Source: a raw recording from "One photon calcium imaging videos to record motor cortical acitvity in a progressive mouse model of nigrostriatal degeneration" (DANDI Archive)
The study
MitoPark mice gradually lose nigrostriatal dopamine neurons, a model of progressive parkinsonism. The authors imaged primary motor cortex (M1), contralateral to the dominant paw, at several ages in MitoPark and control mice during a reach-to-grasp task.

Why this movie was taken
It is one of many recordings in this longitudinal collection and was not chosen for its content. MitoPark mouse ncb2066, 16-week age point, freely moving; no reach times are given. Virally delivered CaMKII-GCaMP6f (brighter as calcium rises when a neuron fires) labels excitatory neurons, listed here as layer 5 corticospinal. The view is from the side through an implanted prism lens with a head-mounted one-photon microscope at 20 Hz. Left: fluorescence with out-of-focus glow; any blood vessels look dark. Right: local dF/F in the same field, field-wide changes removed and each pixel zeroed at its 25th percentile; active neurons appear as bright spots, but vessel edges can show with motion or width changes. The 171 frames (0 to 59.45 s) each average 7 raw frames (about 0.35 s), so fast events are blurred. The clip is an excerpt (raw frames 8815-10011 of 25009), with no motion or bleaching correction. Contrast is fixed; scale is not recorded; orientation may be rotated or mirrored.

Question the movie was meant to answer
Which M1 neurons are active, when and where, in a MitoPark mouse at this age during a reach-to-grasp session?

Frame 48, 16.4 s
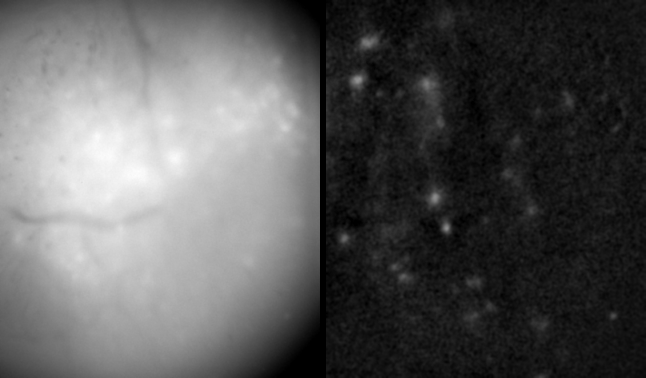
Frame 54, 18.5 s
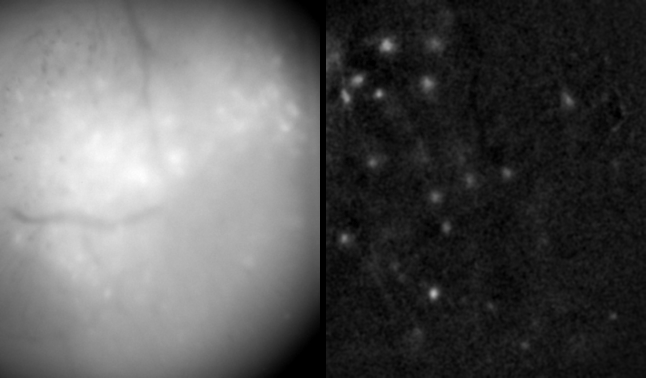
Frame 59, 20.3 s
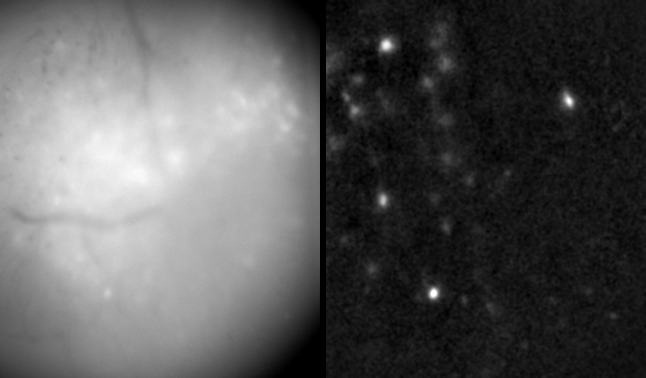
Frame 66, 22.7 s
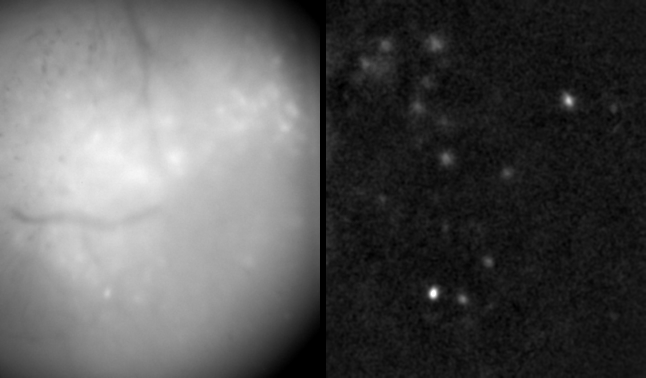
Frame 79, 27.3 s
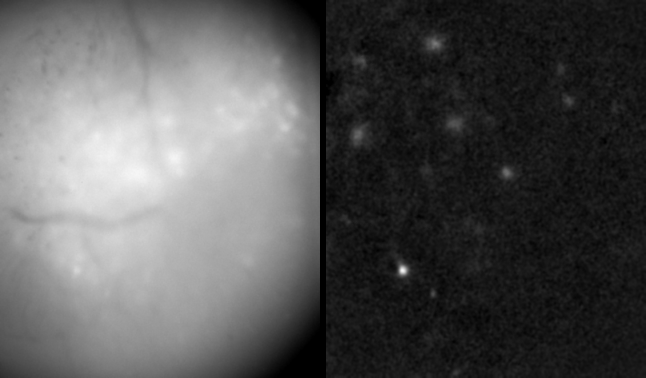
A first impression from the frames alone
Three touching neurons take turns, and one goes dark while its neighbour is sustained. Seen: the compact cell that bursts three times at 28.5-34.6 s lies at the same place as signals near 17, 18.5, 22.7 and 27 s and as the 'close partner' that emerges at 50-52 s and lingers near 56 s. The notes treated these as separate cells. It is not seen while the adjacent soma fires strongly from 38 to 49 s and returns as that soma dims. A third adjacent cell then becomes strongest from 54 s. Inference: alternation within a tight cluster could reflect disynaptic inhibition or switching between inputs. The saturated neighbour's glare could also hide a weak signal.

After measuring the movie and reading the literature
Close neurons active in sequence, probably by coincidence
One neuron near a very active neighbour really does fall silent for about seven seconds and then returns, but this happened once, the neuron is equally silent when the neighbour is quiet, and nothing measured shows that one cell suppresses the other.

First, what could not be tested. Deciding whether A suppresses B needs demixed traces from the whole session aligned to reaches; only one minute, rendered to 8 bits, was available. One of my own tests, silence during a neighbour's sustained epoch, fails to flag this very pair, so I do not use it.

What is seen. A compact neuron, B, lies about 16 px from the brightest cell, A. The flashes near 17-27 s, the bursts at 28.5-34.6 s and the 'close partner' at 50-52 s come from one point, while the field drifts by less than a pixel. B makes nine events, fades as A climbs, sits at baseline from about 41.5 to 49 s, and fires again at frames 144, 148 and 162. The silence is not glare: B never saturates, the left panel agrees, and injected B events of amplitude 50 were recovered in 21 of 21 frames. Weaker events could be missed.

What is not seen. The cells do not touch, and three cells do not take turns: C rises while A is high, and A and C rise together at 152-155.

Why coincidence is likelier. This is one pair with one switch off and one return. B is just as silent early on, when A is silent too. Most cells active before A's epoch are quiet during it, including 18 of 27 beyond 100 px. The A-B correlation is -0.65 from frame 47, a window picked after looking, but -0.28 over the clip (p 0.22), and rises alone are not significant. Random event times leave B's gap empty with probability 0.06-0.13.

What speaks against me. In frames 47-171 A is B's most anticorrelated partner of 65. Only 2 of 24 quieted cells came back, B among them. With windows that capture A-B, strong alternation is slightly commoner in close pairs: 2/33 against 18/1805 here, and 6/468 against 168/31386 over five movies (p 0.044). The two control mice each contribute one such close pair, pairs share cells, and background subtraction can add negative correlation between neighbours, so this does not establish inhibition.

Literature. The source paper pools corticospinal pair correlations and finds no group difference; no passage read treats neighbour alternation. Slice work shows bursts inhibiting all neighbours within tens to hundreds of ms; in vivo, one cell alters very few neighbours.

Verdict. Shown: one cell, a real silence, a real return. Inferred: separate drives with coincidental timing, about 80%; input switching about 13%; local suppression about 5%.

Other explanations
(1) Local disynaptic inhibition driven by A (about 5%). For: B stops as A climbs; weak near excess of alternating pairs. Against: B is silent without A, restarts with A elevated, and C fires during A's high epoch. Untested: no inhibitory cell recorded, no stimulation.
(2) Opposite task or behavioural tuning, i.e. input switching (about 13%). For: the source paper reports cells positively and negatively related to movement. Against: nothing direct; untested because there are no reach times and only one switch.
(3) Glare or saturation hides normal-size B events (under 2%). Against: left panel at baseline, B unsaturated, amplitude 50 recovered in 21/21 frames. Events below about 50 are not excluded.
(4) Blur-subtraction surround. It can add negative correlation between nearby cells and may contribute to the near excess and to B's dip below baseline on the right. It does not explain the missing bursts, absent also in the left panel.
(5) Focus or motion shift. Rejected: drift SD under 0.15 px; A and C remain visible.

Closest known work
Nearest opened: PMC13252005 (passages read). Same: the collection, pairwise calcium correlations, mixed movement relations. Differs: no neighbour-distance or alternation analysis in what was read. Left as new: only a description of one pair's single alternation.
PMC2935452 (passages read): layer 5 bursts inhibit neighbouring pyramidal cells through Martinotti cells. Same: proposed mechanism. Differs: slice, delays of tens to hundreds of ms, affects all neighbours when four or more cells burst.
PMC5911487 (passages read): in vivo stimulation of one V1 cell changes under 1% of neighbours, a few suppressed. Differs: area, layer, causal test.
PMC9620742, PMC10175564, PMC5871355 (search openings only, not opened): heterogeneous layer 5 / corticospinal activity; CNMF-E.
PMC13483955 (opened, only a 1,733-character record, no match).

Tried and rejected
Not runnable: CNMF-E on raw data, the full 25,009-frame session, reach alignment.
Failed control: the 'silence during a neighbour's sustained epoch' test does not flag A-B itself as silent, because B's decay falls inside A's epoch, and in a check it skipped A. Its results (near 8/18, far 309/825; near 7/16, far 231/501, p 1.0) are therefore not used as evidence.
Corrected: a check's main-movie close pair was a different pair (18 px apart); its windows missed A-B. The test was rerun with windows that capture A-B and then showed a weak near excess. I earlier called the 14-week movie motion-contaminated; measured drift there is modest (SD 0.16-0.26 px), so its 6/56 near and 172/2649 far are simply reported as unexplained.
A check's annulus subtraction contained the neighbour and inflated negative close pairs and the A-B rise anticorrelation (shift p 0.0); both fell away without it.
A check errored.
Data limits: 7-frame averaging (0.35 s) hides fast order and single spikes but cannot create a 7 s silence; the 60 s excerpt, one of about 21 in the session, can make a chance sequence look like a rule; 8-bit rendering and A's saturation leave A's amplitude unknown.

